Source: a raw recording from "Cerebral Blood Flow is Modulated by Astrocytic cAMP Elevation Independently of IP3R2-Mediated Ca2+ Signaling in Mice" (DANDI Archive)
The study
The authors ask whether a rise in cAMP in astrocytes, which wrap the brain's blood vessels, changes vessel diameter, and whether this needs calcium release through IP3 receptor type 2. Test mice express bPAC, an enzyme that makes cAMP under blue light, in cortical astrocytes.

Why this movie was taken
It is one of many recordings, from the control group compared with bPAC mice; what the controls express instead of bPAC is not stated. Female C57BL/6j mouse, 11 weeks, ketamine-xylazine anaesthesia; somatosensory cortex from above, one-photon macroscope, 560 nm excitation. A red astrocytic calcium indicator brightens as calcium rises; vessels are dark and single cells are not resolved. Left: fluorescence, fixed contrast. Right: smoothed change from the first 14 s (mid-grey none, white brighter, black dimmer; black to white is -20% to +20%). A 25 ms blue-light pulse is expected at about 14 s, but is neither stored nor clearly visible in the file. The clip is an excerpt, 0 to 89.4 s, 150 frames about 0.6 s apart, each averaging three raw frames. Scale not recorded. Motion and bleaching are uncorrected; blood volume, movement and bleaching also alter brightness.

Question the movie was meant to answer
In a control mouse, does astrocyte calcium fluorescence or vessel appearance change after the blue-light pulse, and if so when and where?

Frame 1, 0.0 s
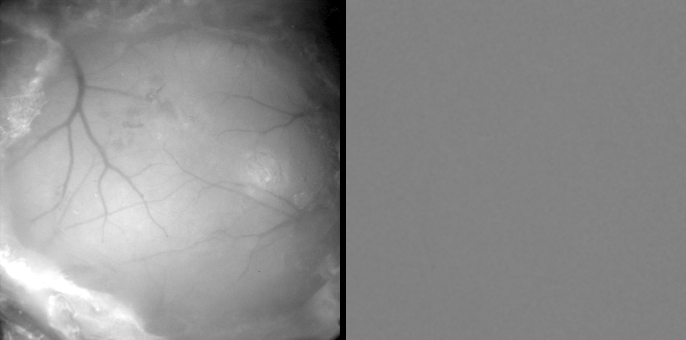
Astrocytes in the mouse somatosensory cortex are at rest under anaesthesia, and their calcium indicator gives a diffuse glow pooled from many cells and their fine processes. Pial vessels cross this glow as dark branching trees, because blood carries no indicator and haemoglobin absorbs strongly near 560 nm. One thick trunk divides into successively finer branches, and thinner trees reach in from the opposite edge of the window; arteries and veins cannot be assigned with confidence from this view.

From other work, astrocytes wrap vessels with endfeet, and Gq-coupled receptors raise their calcium through IP3, which opens type 2 IP3 receptors on the endoplasmic reticulum. Calcium and cAMP signals in these cells may both influence the smooth muscle and pericytes that set vessel diameter. In test mice, blue light makes bPAC produce cAMP; this control should lack that step, so it tests what the light pulse, anaesthesia and spontaneous activity do by themselves.

At this moment the change map is almost uniformly mid-grey, so astrocyte calcium lies close to its average for the first 14 s, with no local hot spot or travelling wave. No vessel outline stands out in the map either, so nothing suggests a diameter or blood-volume shift from baseline.

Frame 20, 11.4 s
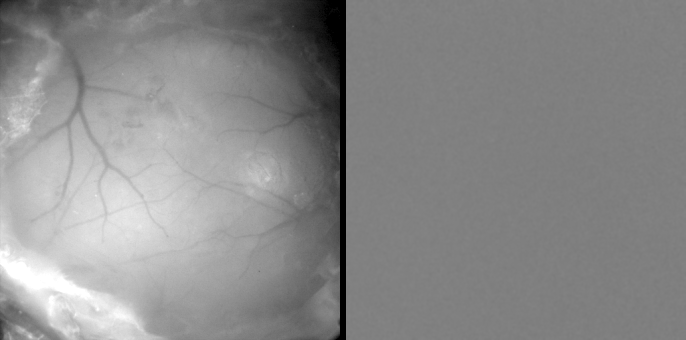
The astrocyte network stays at its resting calcium level through these last seconds before the expected blue-light pulse. No patch of cortex brightens and no wave spreads between neighbouring astrocytes. The cortex dims very slightly and evenly, by roughly half a per cent. Photobleaching of the indicator or a small drift in illumination probably explains this better than a synchronous fall in calcium, though the frames cannot separate them.

The thick pial trunk and its branches keep the same course and width, but the blood in them absorbs a little more light for a moment: the tree shows as a barely darker trace at about 4.8 to 5.4 s, roughly 0.2% below its surroundings, then fades. The vasculature therefore already fluctuates slightly before any light is due. From other work, ketamine-xylazine suppresses much spontaneous astrocyte calcium signalling, which would fit the quiet cortex; brief events in single cells or endfeet could still be lost in the pooled glow. This gives a stable calcium baseline against which even a modest widespread response to the pulse should show.

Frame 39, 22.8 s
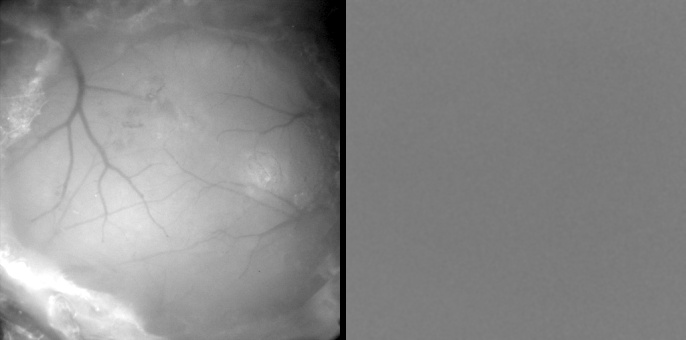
The control astrocytes show no detectable calcium response in the roughly 9 s after the expected blue-light pulse. No patch of cortex brightens, no wave spreads, and the vessel surroundings, where endfeet are concentrated, do not brighten lastingly relative to the tissue between them. The cortex only continues its slow, even dimming, to less than 1% below baseline. Because this began before the pulse and shows no step around it, bleaching or illumination drift remains the likelier cause, although a small rise in blood volume absorbing more light cannot be excluded.

The pial trunk lightens faintly at about 14.4 to 15.0 s, by roughly 0.2% against its surroundings, and has lost this by 16.2 s. The timing falls near the pulse, but the change is no larger than the darkening of the same tree near 5 s, so it is probably part of ongoing vascular fluctuation and not a response. From other work, light alone can relax arterioles in mice without light-sensitive proteins, depending on its energy (PMC5290324); dilation should darken the vessels, and no lasting darkening or widening follows here. This is what a mouse without light-driven cAMP production should show, although a slower or purely local response remains possible.

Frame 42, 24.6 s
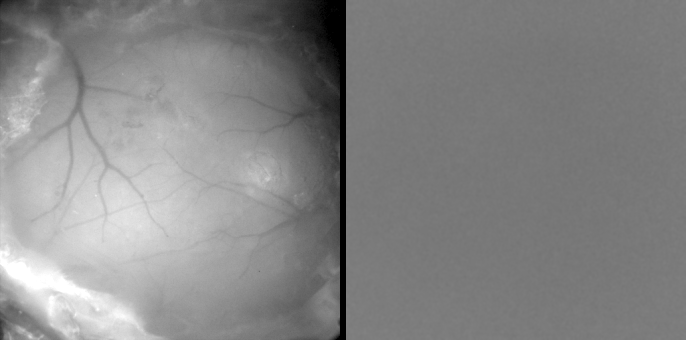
The control astrocytes still show no calcium rise about 10 s after the expected pulse. Over these 1.8 s no patch of cortex brightens, no front spreads from cell to cell, and the tissue along the vessels, rich in endfeet, behaves like the tissue between them. The cortex is marginally dimmer in the last frame, broadly and without a sharp border, by a fraction of a per cent to about 1%. A shift that small in a single frame could be flicker, so it does not count as an event unless it persists.

If it does deepen, slow bleaching alone would explain a faster fall poorly. A rise in blood volume absorbing more light, slight tissue movement or a real calcium decrease would then need weighing. For now the pial vessels keep their apparent calibre and leave no outline in the map, so the frames give no evidence of a vascular response.

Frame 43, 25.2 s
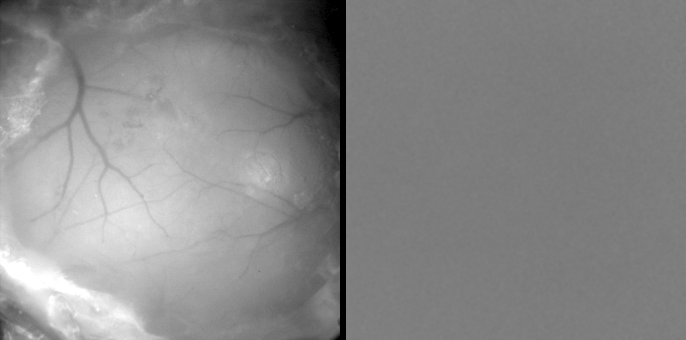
The control astrocytes remain at resting calcium about 11 s after the expected pulse, and the slight dimming seen at 24.6 s has not deepened. Within 0.6 s the cortex returns to about half a per cent below baseline, as broadly and evenly as it dimmed, with no patch leading and no front passing between astrocytes. The dip therefore does not count as a calcium event.

Bleaching could not reverse like this, and pooled astrocyte calcium or blood volume would be expected to change more gradually and less uniformly. The margins dip together with the central cortex, so illumination flicker is the likeliest cause. The slow dimming described earlier is a steadier trend underneath such flicker.

The pial vessels keep their apparent calibre and leave no outline in the map, so there is still no sign of a vascular response.

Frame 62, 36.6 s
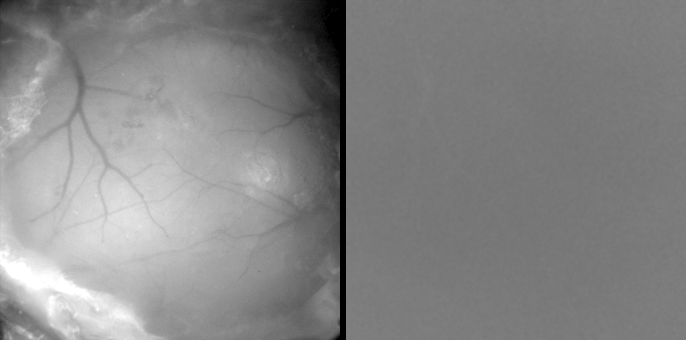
The control astrocytes stay near resting calcium through about 23 s after the expected pulse. No patch of cortex brightens beyond the frame-to-frame flicker and no front passes between cells. Overall signal sits about 1% below baseline, still most simply explained by slow bleaching plus illumination flicker.

The blood in the pial vessels, in contrast, fluctuates in how much light it absorbs. The thick trunk and its branches leave a faint trace that is brighter than the surroundings around 27 to 29 s, darker at 30.0 to 31.2 s, nearly absent at 33 to 35 s, and faintly bright again at 36.6 s. Each bright or dark phase lasts a second or more and is only about 0.2%. The thin trees on the opposite edge change with it, more weakly. Astrocyte endfeet are an unlikely source, because a calcium response would not be expected to reverse sign along the vessel like this. The vessels neither shift sideways nor change width, so a slow swing in haemoglobin content or oxygenation, perhaps driven by vasomotion upstream or blood pressure, is more plausible than movement. This is not a sustained response to light.

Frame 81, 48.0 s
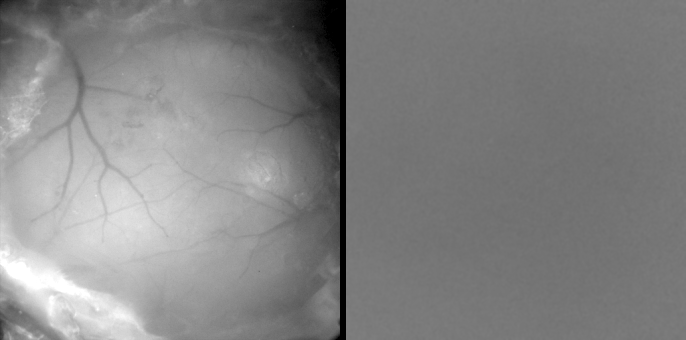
The control astrocytes still show no calcium rise by about 34 s after the expected pulse, so any slow response on this timescale is either absent or too small or local for the pooled glow to reveal. No patch of cortex brightens, and no front passes from cell to cell. The overall signal lies roughly 1 to 2% below baseline, fluctuating slightly, with the central cortex a little dimmer than the margins. That gentle gradient has no border and does not follow the vessels. Uneven bleaching or illumination drift probably explains it, although a small rise in capillary blood volume or a slight calcium fall would look similar.

The faint trace of the pial trunk at 36.6 s fades by about 38 s, and only smaller swings follow up to 48.0 s, while the trunk and branches keep their course and calibre. This supports reading the trace as a passing fluctuation in blood absorption, not a maintained change in vascular tone.

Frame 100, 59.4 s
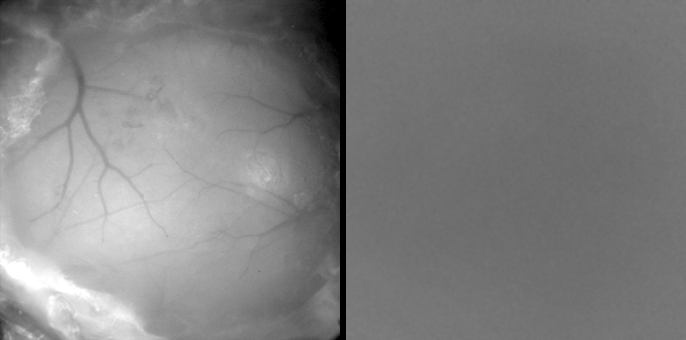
The control astrocytes show no calcium rise by about 45 s after the expected pulse. No patch of cortex brightens and no front passes between cells. Instead, the slow dimming continues to roughly 2 to 3% below baseline, and the central cortex stays slightly dimmer than the margins, so the gradient suspected at 48.0 s now looks persistent. Its smooth shape ignores the vessel tree. Bleaching would produce this if excitation is stronger centrally, though a slow rise in capillary blood volume or a small calcium fall is not excluded.

The pial vessels absorb less light twice in this interval. The trunk and its branches brighten from about 49 to 51.6 s, most at 50.4 s, and more weakly from about 55 to 57 s, with little or no trace at 54.0 and 57.6 s. Each swing rises and falls smoothly over several frames, and the thin opposite trees follow it faintly. That course fits a slow oscillation in the blood's haemoglobin content or oxygenation better than single breaths or heartbeats caught at random, although the slow sampling cannot rule out an aliased rhythm. The trunk's calibre does not change, so there is no sign of maintained dilation or constriction.

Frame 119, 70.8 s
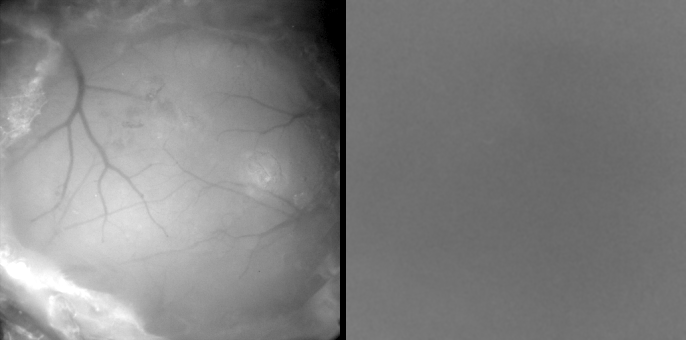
The control astrocytes still show no calcium rise by about 57 s after the expected pulse: no patch of cortex brightens, and no front passes between cells. The slow dimming deepens only slightly, to roughly 3% below baseline, and the central cortex stays a little dimmer than the margins. This gradual continuation without a step still fits bleaching under uneven excitation best, although a slow gain in capillary blood or a small calcium fall remains possible.

The pial vessels continue their slow swings in light absorption. The trunk and its branches brighten from about 60 to 62.4 s and again, slightly more, from 66 to 68.4 s, with little trace from 63.0 to 65.4 s or from 69.6 to 70.8 s. Large and small branches lighten together, without a dark flank, sideways shift or broadening, so a focus change from breathing is unlikely. A passing fall in haemoglobin or rise in its oxygenation along the tree is more likely. The vessels' calibre does not change, so the frames still show no maintained vascular response.

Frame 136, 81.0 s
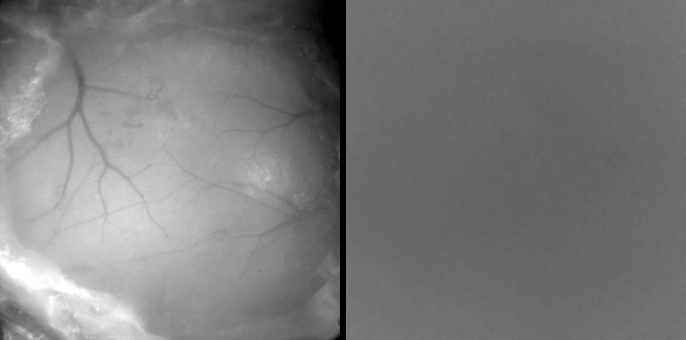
The control astrocytes show no calcium rise by about 67 s after the expected pulse, with no brightening patch and no front passing between cells. The cortex dims a little further, to roughly 4% below baseline in its central part and less at the margins. The drift is still gradual and ignores the vessel tree, so bleaching under uneven excitation remains the simplest account. Part of the extra dimming at 81.0 s may be flicker, and a slow gain in capillary blood or a small calcium fall is not excluded.

The pial vessels lighten twice more, with the trunk and branches brightest at 73.8 s and again at 78.0 s. Each trace builds and fades over about 2 to 3 s, much like the earlier ones, so the oscillation in blood absorption continues at roughly 4 to 6 s per cycle. A maintained constriction or an endfoot calcium response would probably outlast each swing, and the calibre of the vessels does not change, so there is still no sustained response.

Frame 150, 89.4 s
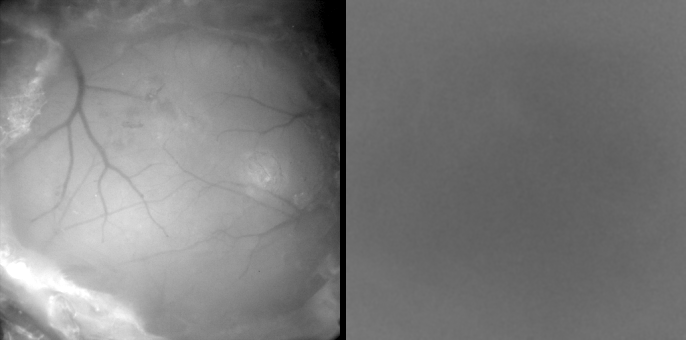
The control astrocytes reach the end of the clip, about 75 s after the expected pulse, without a detectable calcium rise. No patch of cortex brightens and no front passes between cells. The central cortex stays between 4 and 5% below baseline, with little net change since 81.0 s, and the smooth gradient still fits bleaching under uneven excitation, without excluding a slow blood-volume gain or a small calcium fall.

The pial vessels complete two more swings, brightest at 82.8 and 87.6 s, each lasting about 2 to 3 s. These are the clearest of the clip, about 0.5% against the surroundings, and the thin opposite trees now lighten visibly too. Since 50 s the peaks have come 4 to 7 s apart, about 0.19 Hz. In other anaesthetised mice, arterial blood-volume oscillations at 0.06 to 0.2 Hz are treated as vasomotion (PMC12285523). Here the trunk's width stays within about 1%, so the swing is probably in the blood's haemoglobin or oxygen content, perhaps following vasomotion upstream or blood pressure; breathing aliased by the slow sampling is not excluded.

In this control, then, no widespread calcium response and no maintained vascular response follow the expected light pulse, though small local ones could be missed.

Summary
Astrocytes in the somatosensory cortex contribute a pooled calcium glow, crossed by pial vessels that look dark because blood absorbs light and carries no indicator. From other work, Gq-coupled signalling raises astrocyte calcium through IP3 receptor type 2, and whether endfoot calcium sets vessel tone is disputed (PMC10487464). This control should lack light-driven cAMP production.

From 0 to 14 s the astrocytes stay near resting calcium, with only slight, even dimming. After the expected pulse, no patch brightens and no front spreads. A broad dip at 24.6 s reverses by 25.2 s and is probably flicker. The dimming then deepens smoothly, to about 3% at 70.8 s and more than 4% centrally by 89.4 s, probably mainly through bleaching, though a slow blood-volume gain or calcium fall is possible. The pial vessels swing faintly between absorbing more and less light, already at about 5 s and more regularly from 50 s onward, without change in calibre. These swings probably reflect a slow oscillation in the haemoglobin or oxygen content of the blood.

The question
The control astrocytes show no detectable widespread calcium response to the expected pulse, and the vessels show no maintained dilation or constriction. The movie answers this partly. The frames at 22.8, 24.6 and 36.6 s show no prompt rise, and those at 70.8 and 89.4 s show no delayed one. In a companion recording of a bPAC mouse, the cortex brightens by about 9% within 10 s of the pulse, so a response of that size would be obvious here. The slow dimming begins before the pulse and has no step at it, so it cannot be assigned to light. The faint lightening of the trunk at 14.4 to 15.0 s is no larger than the swings before the pulse. The control matters because light alone can dilate vessels in mice without light-sensitive proteins (PMC5290324). Pulse delivery is not confirmed in the file, single cells are unresolved, and uncorrected drift could hide small changes. One control recording cannot test the role of cAMP or IP3 receptor type 2; that needs bPAC mice and receptor-deficient mice.

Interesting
1. The pial trees lighten repeatedly, with peaks at 50.4, 55.8, 61.8, 67.2, 73.8, 78.0, 82.8 and 87.6 s, 4 to 7 s apart. Each peak spans several frames, and the trunk's width stays within about 1%, so slow changes in haemoglobin or oxygenation are likelier than movement, focus or calibre. Vasomotion upstream or blood pressure could drive them; aliased breathing is not excluded. I am confident of recurrence, less of cause. Faster imaging with respiration, blood pressure and two-wavelength reflectance would test this.

2. The thick trunk and the thin opposite trees lighten in step, the thin trees more weakly even allowing for their paler baseline. A shared systemic or upstream rhythm would do this, with artery and vein differences setting its size. Confidence in the common timing is good, in the reason for the difference low. Vessel typing by flow direction, with line-scan diameters, would help.

3. The central cortex dims more than the margins, and two other control recordings under the same anaesthesia dim in a similar way, though less. Uneven bleaching is likely; but the rate varies between about 0.3 and 0.7% per 10 s, so capillary blood gain or falling astrocyte calcium may add to it. I am fairly confident of the gradient, not its origin. A calcium-insensitive red fluorophore, reflectance imaging of blood volume and a no-pulse recording would separate these.

